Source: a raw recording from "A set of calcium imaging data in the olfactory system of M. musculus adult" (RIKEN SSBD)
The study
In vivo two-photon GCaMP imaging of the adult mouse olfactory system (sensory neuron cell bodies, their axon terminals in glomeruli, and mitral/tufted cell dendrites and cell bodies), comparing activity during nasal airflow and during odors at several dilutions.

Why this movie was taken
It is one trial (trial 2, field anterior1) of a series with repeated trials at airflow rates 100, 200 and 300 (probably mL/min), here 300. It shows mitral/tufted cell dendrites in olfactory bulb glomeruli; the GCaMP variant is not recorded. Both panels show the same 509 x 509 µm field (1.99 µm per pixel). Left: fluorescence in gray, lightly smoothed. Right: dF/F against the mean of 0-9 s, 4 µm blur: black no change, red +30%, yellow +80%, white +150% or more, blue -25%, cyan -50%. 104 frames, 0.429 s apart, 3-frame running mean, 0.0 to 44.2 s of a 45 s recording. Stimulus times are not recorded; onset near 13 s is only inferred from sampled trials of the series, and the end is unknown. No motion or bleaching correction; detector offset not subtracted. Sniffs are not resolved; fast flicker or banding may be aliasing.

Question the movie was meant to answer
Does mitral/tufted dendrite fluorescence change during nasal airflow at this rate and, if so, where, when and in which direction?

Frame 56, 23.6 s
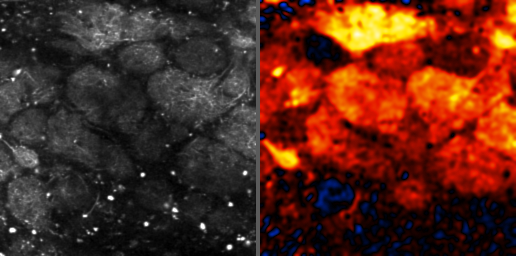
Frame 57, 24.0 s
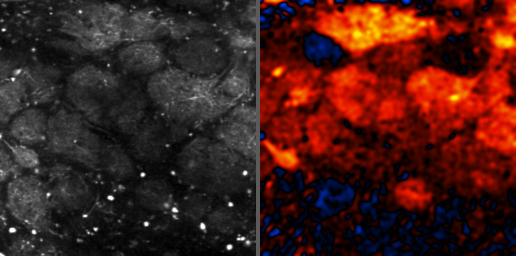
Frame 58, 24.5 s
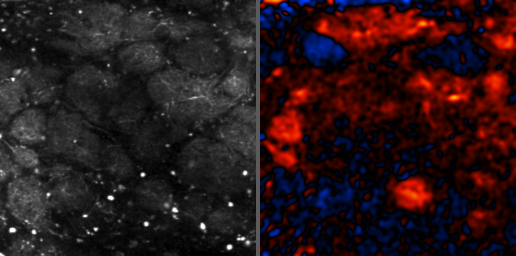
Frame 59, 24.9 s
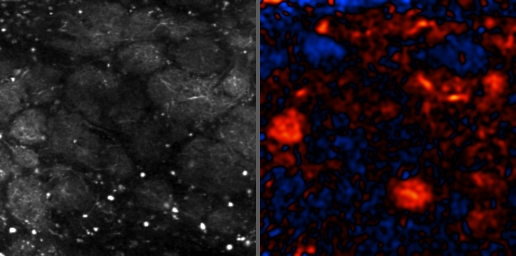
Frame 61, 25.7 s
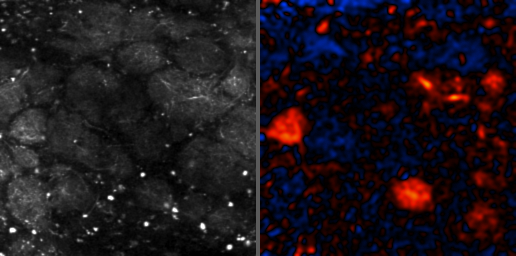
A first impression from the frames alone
Glomeruli spared, faded or suppressed during the shared response switch on as it collapses, each with its own latency. Seen: while every strongly driven tuft falls (23.6 to 24.9 s), the glomerulus below the centre climbs from about +16 to +34% and the upper rounded one from near baseline to about +29%. The corner one passes from negative to positive at about 24 s. The lower rounded one, held near -6%, turns positive only near 26.5 to 27 s. The first two rise during the fall, so they are not passive recovery. My notes say these late rises recur in three other trials at this rate. Inference: release from lateral or periglomerular inhibition, or an offset response of sensory neurons. A simpler alternative is that the airflow washes ambient or self odour out of the nose, and those glomeruli respond when it returns. The spread of latencies argues against one global cause such as a brightness change.

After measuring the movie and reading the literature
Some glomeruli light up when nasal airflow stops
When a pulse of air through a mouse's nose appears to end and most smell-processing units go quiet, four units in the imaged patch become active for several seconds, in all four repeats at the highest airflow and more weakly or not at all at lower airflow.

The claim needs two tests that this dataset cannot give: a changed airflow duration and a trial without airflow. What follows is a well-repeated observation whose link to airflow offset is likely but unproven.

Most tufts here are strongly excited by airflow and collapse together at 23.5-24.1 s. In the named movie four other glomeruli brighten: below-centre 15 to 34%, upper-left 6 to about 30%, corner from negative to a peak of 18%, lower rounded from -6 to about +12%. The reader saw this correctly.

Counted, the fast step exceeds the largest sham step in 12 of 12 glomerulus-trials at 300 (three glomeruli, four trials), 3 of 3 at 200 and 0 of 3 at 100. The lower rounded one has only a later rise. Late maps correlate 0.87-0.94 among the 300 trials and are unrelated to the airflow-on maps. Regions drawn from one trial alone hold in the other 300 trials, and rings around three glomeruli fall while the inside rises. Drift, brightness and scattered light are therefore poor explanations; frame averaging only blurs timing.

Several results cut the interpretation down. Three glomeruli start within the time resolution and one about 1 s later, so 'each with its own latency' is not shown. Below-centre does not rise above its airflow-end mean at 200 or 100. In the 100 trial three of the four begin to rise before airflow ends, and no fast step follows. A slow, flow-independent hump is clear only in the upper-left (6 of 6 trials); the lower rounded rise shrinks with flow.

The cause is not tested. Release or rebound from inhibition fits the fast step, its weakening at lower flow, and the below-baseline levels in two glomeruli. It does not fit the upper-left hump, which develops after the driven field is silent, and two glomeruli were not below baseline first. PMC8059884 finds M/T suppression mirrored in its input. Rebound in sensory neurons or odour returning to still air remain open; simple return of odour would not overshoot.

OFF responses in 2% of responding glomerular regions and rebound in inhibited juxtaglomerular neurons are published for odour (PMC3578271), with duration varied. What remains new is the same kind of response with airflow, in M/T dendrites, weaker at lower flow, in one field. The likely source paper (Iwata et al. 2017, inferred) was not readable and may plot it. I score it as a new case of a known kind.

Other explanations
1. OFF response or rebound in sensory neurons, passed on to M/T dendrites (about 25%). For: PMC8059884, M/T suppression nearly always matched by suppressed glutamate input. Not tested: axons not imaged in the movies opened.
2. Self or ambient odour washed out by airflow, then returning (about 20%; more for the upper-left hump). For: slow, glomerulus-specific, flow-independent hump. Against: rises overshoot the pre-stimulus level (late means 8-33% at 300), and two of four glomeruli never fell below baseline; needs accumulation or rebound as well. Not testable here.
3. Breathing or arousal change at flow end (about 8%). For: PMC3610170, apparent offset responses from sniff bursts in awake mice. Against: driven tufts do not join in. No breathing trace.
4. Delayed response to airflow onset (about 5%). All six trials appear to share one duration; rises before airflow end in the 100 trial count for it.
5. Imaging or processing artefact (<3%). Scattered light from falling neighbours would lower these regions; it probably hides suppression during airflow, as glomerulus (62,47) goes clearly negative only after its neighbours fall. Axial motion cannot be measured, but puncta are nearly flat and the late map is specific.

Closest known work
Nearest opened: PMC3578271. OFF responses in 3% of responding juxtaglomerular cells and 2% of 91 responding glomerular regions, shown to follow offset by varying odour duration; 4 of 7 inhibited neurons rebounded above prestimulus firing. Same: OFF and rebound in the glomerular layer. Left as new: airflow instead of odour, M/T dendrites, weakening at lower flow. Stronger there: duration was varied.
PMC8059884 (opened): suppressed M/T calcium matched by suppressed glutamate input; odour; speaks against lateral inhibition.
PMC8127944 (opened): cites rebound in tufted cells and adds 1 s to its odour window; odour plumes.
PMC3610170 (opened): apparent odour-offset responses from sniff bursts.
PMC13116878 (opened): nostril plugging lowers basal glomerular activity; no offset excitation in passages read.
PMC3027679 (opened): deodorised flow in rat bulb; no offset excitation in passages read.
PMC11908152: no match for the offset words searched.
PMC4633092: not open.

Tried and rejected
Cannot be run: airflow-duration change, no-airflow trial, filtered air, axon imaging, GABA block.
Rejected: drift and repeated frames; field brightness (puncta); chance (sham steps and maps); choice of regions on the tested data (regions from trial 300_1 alone); spill-over from surroundings (rings).
Projection, averaging, excerpting: single plane, no projection, whole 45 s shown. The 3-frame mean blurs timing by ±0.4 s, but cannot create a rise of several seconds. dF/F with offset not subtracted rescales percentages, not sign.
Against my own earlier reading: I first described a general slow, flow-independent part. Only the upper-left supports it clearly; below-centre has none in 5 of 6 trials, the corner's is near its sham level, and the lower rounded one shrinks with flow. Glomerulus (62,47) turning positive late is weak in one of four 300 trials (z 1.5). Regions in driven tufts that stay above the prestimulus level afterwards are decays, falling in every trial, and are not counted.

